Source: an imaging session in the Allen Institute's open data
# A hundred micrometres deeper, visual cortex reports that the picture has changed

In the visual cortex of this mouse, two sheets of excitatory neurons lay about a tenth of a millimetre apart. They were equally informative about which picture was on the screen. They differed sharply in whether they marked the moment when one picture replaced another, the event that earned the mouse water. The deeper cells tripled their response at that moment, while the cells above them raised theirs by about half. The same split appeared in three visual areas, so depth mattered more than area.

The deep burst behaved like a sensory memory more than a decision. It grew with the time since a picture was last seen, it occurred when the mouse failed to respond, and it was nearly absent when she licked by mistake.

## The circuit and the task

Primary visual cortex (V1) receives the eye's signals through the thalamus and feeds higher visual areas, including the lateromedial (LM) and anterolateral (AL) areas. In each of these three, excitatory neurons carrying the calcium indicator GCaMP6f were imaged at two depths, about 11 times a second. The 289 "upper" cells lay at 175–195 µm, in layer 2/3. The 155 "deep" cells lay at 275–281 µm. Eight more deep cells in the anteromedial area bring the total to 452.

That depth is nominally near the border of layers 3 and 4, but the deep cells' layer is uncertain. Nearly a quarter of them were more than 15 µm wide, against 3% of upper cells, and the large ones in LM and AL resemble layer 5 pyramidal neurons.

The mouse, a seven-month-old female in the Allen Institute's Visual Behavior project, watched a photograph flash for 0.25 s every 0.75 s. After a variable number of repeats it changed to another of eight, and a prompt lick earned water. Licking too early postponed the change. Occasionally a flash was omitted. She had trained on a different picture set, and this was her fourth session with the present one. Over an hour she caught 138 of 184 changes (75%), typically licking at 0.45 s. She also licked at 12% of repeats, and at 7 of 27 moments (26%) when a change was due but withheld.

Activity here means calcium events, which probably reflect bursts more than single spikes. They were rare, about one a minute in the median cell. A cell's "response" is its activity 0.05–0.55 s after a flash begins. Ranges in brackets are 95% confidence intervals, and shaded bands around curves are standard errors.

## Deep cells mark the change in all three areas

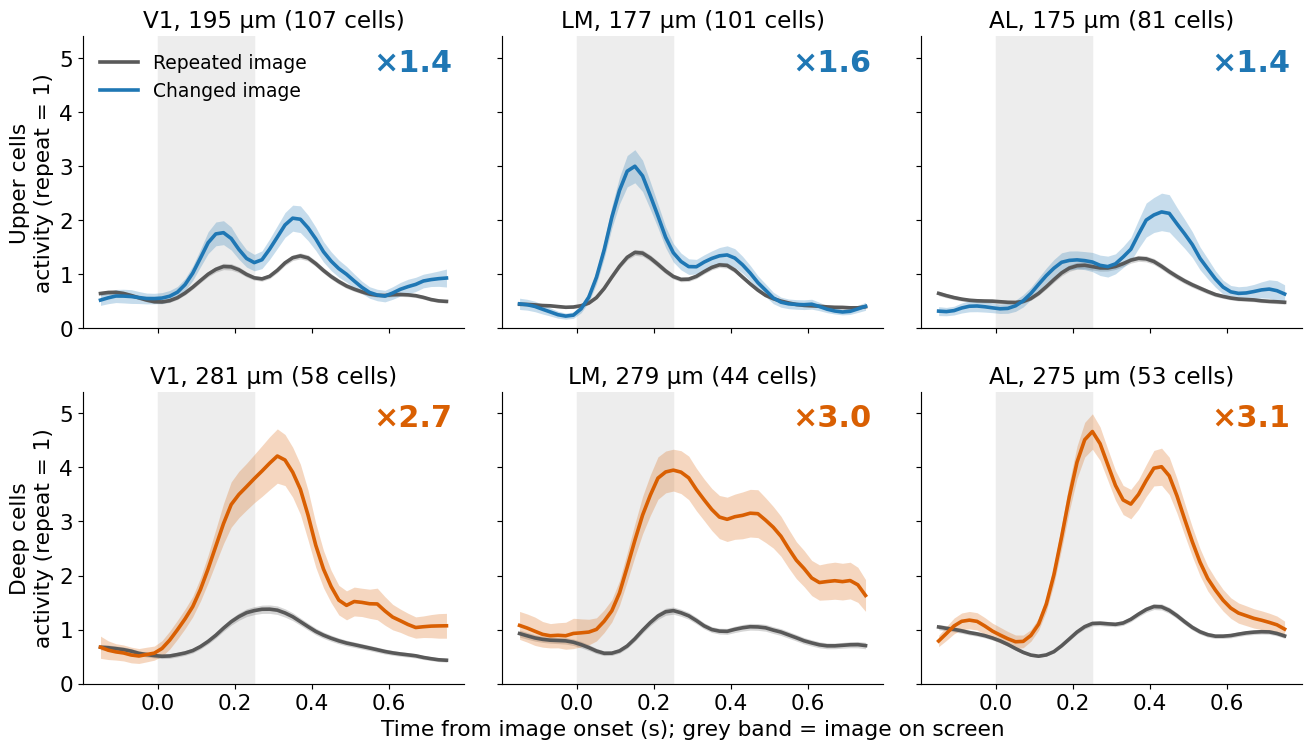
Deep cells responded 3.0 times as strongly (2.7–3.4) to a picture that had just appeared as to the same picture after five or more flashes. Upper cells responded 1.5 times as strongly (1.3–1.6). The deep ratios were 2.7 in V1, 3.0 in LM and 3.1 in AL, against 1.4, 1.6 and 1.4 above them. The eight anteromedial cells, at 2.7, resembled the other deep cells. The deep AL cells were much the most active and supplied 63% of the summed deep response to changes.

Of the deep cells, 50 (32%) individually favoured changes, compared with 19 upper cells (7%). They were not all-purpose alarms: the typical one gave half of its change response to a single picture. The burst was also small in absolute terms. An average change recruited 7.4 of the 155 deep cells, and a repeat recruited 2.6.

The split held for all eight pictures, in each third of the hour, and whether the mouse ran or sat still. Without the ten deep cells that contributed most, the deep ratio was still 2.3. The upper planes carried a brightness artefact tied to licking, but the split was present in the first 0.3 s, before the lick (3.3 against 1.6), and on missed changes (2.5 against 1.4). It was weaker in the mesh of axons and dendrites around the cells, so that background is unlikely to be its source. The split is one of degree, however. Upper LM cells had a clear early change response, 1.8 times their repeat response.

The probable mechanism is adaptation. Inputs driven by the repeated picture weaken, and a new picture arrives through rested ones. Other work found that depressing synapses can account for both neural responses and mouse errors in this task (PLoS Computational Biology 2021, PMC8480767). A study of V1 with oddball stimuli found simple adaptation in layer 4 and a later, true surprise signal in layer 2/3 (2023 preprint, PMC10153128). The present task cannot separate the two, and with the deep cells' layer uncertain, depth does not settle the matter.

One result argues against the deep cells simply passing their burst upward. Among cells driven by picture onset, upper cells peaked first, at a median of 0.18 s against 0.23 s. That gap is less than one imaging frame and is only suggestive.

## Both depths name the picture, but the change is read mainly from the deep cells

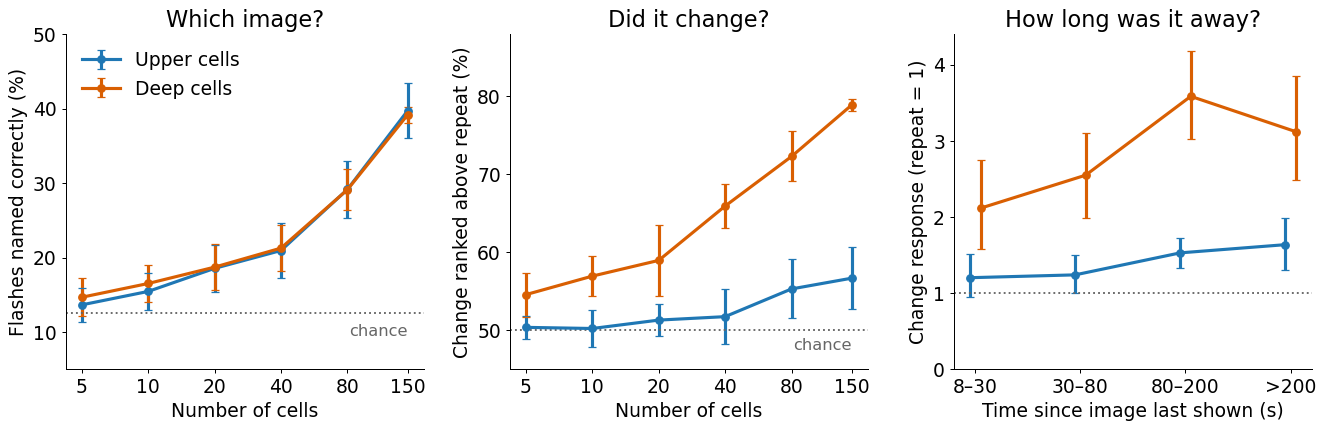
Picture preference was common at both depths, in 52% of upper cells and 60% of deep cells. Individual cells were unreliable, however. The median selective cell produced a detectable event on only 5% of flashes of its best picture.

The picture's identity therefore had to be pooled from many cells, and the two depths supplied it at the same rate (left panel). From the first 0.3 s of a single flash, a readout tested on flashes it had not seen named the picture 21% of the time with 40 cells of either kind, where chance is 12.5%. It reached 40% with 150 upper cells and 39% with 150 deep cells. All 452 cells gave 62%, or 72% with the whole response.

The change was a different matter (middle panel). For a picture the readout had never been trained on, 150 deep cells ranked a change above a repeat 79% of the time, where chance is 50%. The same number of upper cells managed 57%, about what ten deep cells achieved.

The deep cells did not even need individual weights. Their summed activity scored 84%, against 67% for the sum of all upper cells. A downstream neuron could in principle detect a change by adding up deep inputs indiscriminately. Each picture recruits different cells, but the total rises whichever picture is new.

## The cells remember a picture for about a minute

Deep cells responded less to a returning picture if they had seen it recently (right panel above). When it had been away for less than 30 s, their change response was 2.1 times the repeat level (1.5–2.8). After 30–80 s it was 2.5 times, and after more than 80 s it was 3.4 times (3.0–3.9). Upper cells followed a shallower course, from 1.2 to 1.6.

This memory survived the showing of other pictures in between, and it belonged to the particular picture. Time away correlated with the deep response at 0.30 after allowing for picture, running, pupil size, recent reward and time in the session. The time since some other picture had been shown predicted nothing. A longer absence also meant more intervening pictures, so either could be what erases the trace.

There was fast recovery too. One omitted flash, which stretched the grey gap from 0.5 to 1.25 s, raised the next deep response 1.6-fold. The synaptic model cited above recovers with a time constant of 1.5 s, which could explain this fast part but not the slow one. A second process probably operates, perhaps a slower form of synaptic depression or a lingering rise in inhibition onto recently active cells.

There is a hint of a much longer memory. To my knowledge, two of the eight pictures are carried over from the training set, although the session's records do not confirm this. In upper cells those two evoked the weakest onset responses of the eight, about half the response to the others. In deep cells the shortfall was small, 10–15%, and came from only one of the two. The mouse caught 61% of changes to them and 80% of changes to the rest, with one picture causing most of the difference. Familiar pictures are known to drive layer 2/3 excitatory neurons less (eLife 2020, PMC7043888). With only two pictures, though, their content could explain the difference equally well.

## The burst precedes the lick but does not command it

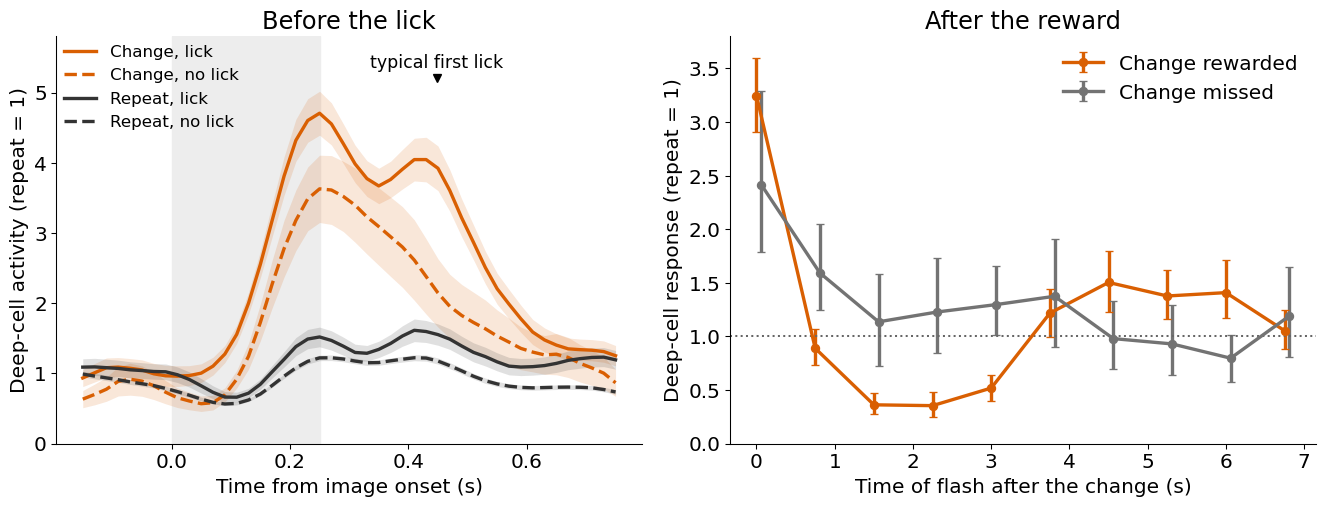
The deep burst peaked about 0.25 s after the change, some 0.2 s before the typical lick (left panel). In the first 0.3 s, deep activity was 3.6 times the level on ignored repeats when the mouse caught a change, and 2.7 times when she missed it. Before a mistaken lick at a repeat it was only 1.2 times that level. The cells mostly followed the screen.

They had some relation to the choice. With picture and behavioural state taken into account, deep activity ranked a caught change above a missed one 66% of the time (p = 0.001). Upper activity was at chance. A third of the misses were followed by a late lick, so some had probably been noticed. Among caught changes, a larger burst went with a slightly faster lick, but only after the same allowances (correlation −0.2).

Omissions give the clearest dissociation. The mouse licked at only 2% of the gaps themselves, but at 46% of the flashes that followed, although the picture was unchanged. The adaptation model predicts this error, because rested synapses make the old picture look new. Yet the deep response to those flashes was no larger when she licked (1.5 times the repeat level) than when she did not (1.9 times). Both were smaller than the response to changes she missed.

A simple threshold on these cells therefore cannot explain her choices. The background of axons and dendrites did brighten slightly before mistaken licks, ranking them above ignored repeats 65% of the time. That could reflect unrecorded inputs or the start of movement. My guess is that the burst is one piece of evidence, combined elsewhere with timing and the urge to lick.

## Drinking quiets the deep cells for three seconds

After a rewarded change, deep cells lost about two thirds of their activity (right panel above). Their responses to the flashes 1.5 and 2.25 s later fell to 36% (28–44%) of the ordinary repeat level. Activity between flashes fell almost as far, so the quieting was not specific to vision. The cells recovered by about 3.75 s and then overshot by 40–50% for three flashes.

Adaptation does not explain the dip. After missed changes the same flashes evoked 118% of the repeat level, and after unrewarded licks, which came in briefer bouts, 104%. Stopping to drink does not explain it either, since deep responses fell to 38% when the mouse had been still beforehand. Upper cells fell less, to 63% overall and only to 84% when she had been still, though the licking artefact makes those figures less certain.

Electrical recordings from other mice in this task also found that reward mainly suppresses visual cortex, with the effect concentrated in layer 4 (Frontiers in Behavioral Neuroscience 2026, PMC13752079). A shift in neuromodulation or thalamic drive during drinking is a plausible cause, but reward cannot be separated here from the movements of consuming it. Averaged over all changes, this dip would look like very deep adaptation to the new picture, although it appeared only when she drank.

## Running changes which cells respond, probably in part by moving the eye

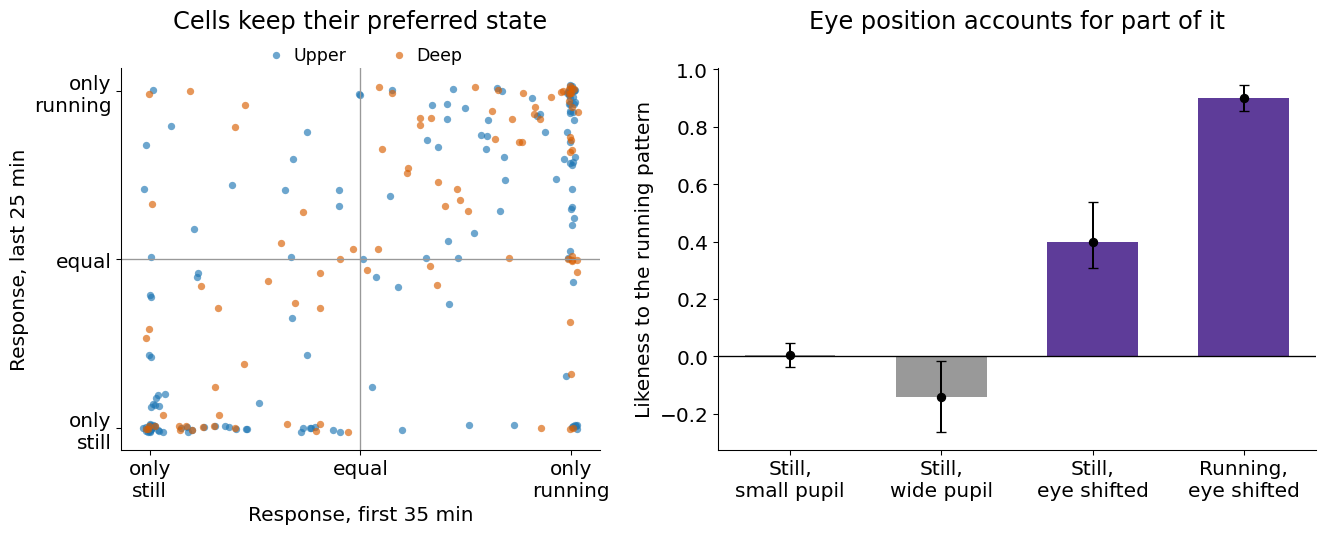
The mouse ran for about a third of the task, mostly in two long spells, and performed similarly in both states. She caught 72% of changes when running and 78% when still. Running raised average responses only modestly, by 15% in upper cells and 21% in deep cells, and in upper AL it lowered them by about a quarter.

Those averages concealed a large exchange of cells. Of 250 picture-selective cells, 81 responded at least twice as strongly during running in both the early and the late part of the session. Another 65 responded at most half as strongly in both parts. Chance would give about 46 such cells in all, against the 146 observed. Early and late preferences correlated at 0.62 (left panel), so slow drift is not the explanation.

The picture code changed as a result. During running, a readout trained on running flashes named 79% of pictures, and one trained on still flashes named 58%. During stillness, the matched readout named 61% and the mismatched one only 37%.

Running is known to alter visual responses, with a sign that varies between areas (Nature Communications 2022, PMC8967903). This mouse suggested an additional, plainer cause. When she ran, her eye moved sideways by about half the resting pupil's radius and stayed there, which must have shifted the pictures on her retina.

Sometimes her eye took that position while she sat still. On a scale where the still pattern of activity scored 0 and the running pattern 0.90, those flashes scored 0.40 (0.31–0.54; right panel). They scored 0.35 even when more than 30 s from any running. Away from running, such flashes came mostly from five episodes in which the brain also slid about 4 µm, but the score followed the eye more closely than the brain. A wide pupil without the eye shift produced no movement towards the running pattern.

About two fifths of the apparent running effect thus went with eye position, probably because it places different parts of each picture in the cells' receptive fields. The remainder may be true modulation by locomotion. A shift in focus may contribute a little, but resting brightness changed by no more than about 3% in nine cells out of ten.

## Other cells take over when the picture ends

A third of the picture-selective cells responded most after the picture had gone. Among 188 selective cells with consistent timing, 117 peaked during or just at the end of the flash. Another 66 (35%) peaked 0.06–0.31 s after it ended, and five peaked later still. Nine in ten kept their class across separate halves of the trials.

The 66 late responders were nearly silent when a flash was omitted, so they needed a real picture and were not keeping time. Activity in this later period named the picture 45% of the time, but a readout trained on the onset response managed only 22% on it. These are probably offset responses, in which the return to grey supplies a cell's preferred contrast. Because every flash lasted equally long, delayed onset responses cannot be excluded.

About one cell in twenty was more active during omissions than during flashes. These look more like cells released from suppression than detectors of a missing event. Pictures nearly silenced them, and their activity began climbing before the missing flash was due. They were also active during minutes of plain grey, though at less than half their omission level, so a rebound may add to the release. Electrical recordings in this task likewise found ramps that simply continue through the gap (Science Advances 2025, PMC12094227).

The start of the task showed the depth difference in a single event, during which the mouse also stopped running. After five minutes of grey, the first flash evoked the largest deep response of the hour, 14 times the repeat level. The next three evoked 5.7, 2.2 and 1.2 times that level. Upper cells instead held at roughly three to four times their repeat level through the first ten flashes.

The upper cells were not simply hard to drive. A natural film at the end of the session raised activity at both depths to about twice the task average. It reliably engaged 173 cells, including 72 with no detectable preference among the eight pictures.

## What this session suggests

In this animal, upper cells gave an account of what was on the screen that depended only modestly on repetition. Deep cells gave an equally informative account, weighted strongly by how recently they had seen it. Their summed activity was a usable change signal that appeared before the lick without determining it.

This is one session in one mouse, and the two depths were imaged through different optical paths, so the split needs confirming in other animals and in identified layers. If it is general, ordinary adaptation in these deeper cells may supply much of the memory that this task requires.

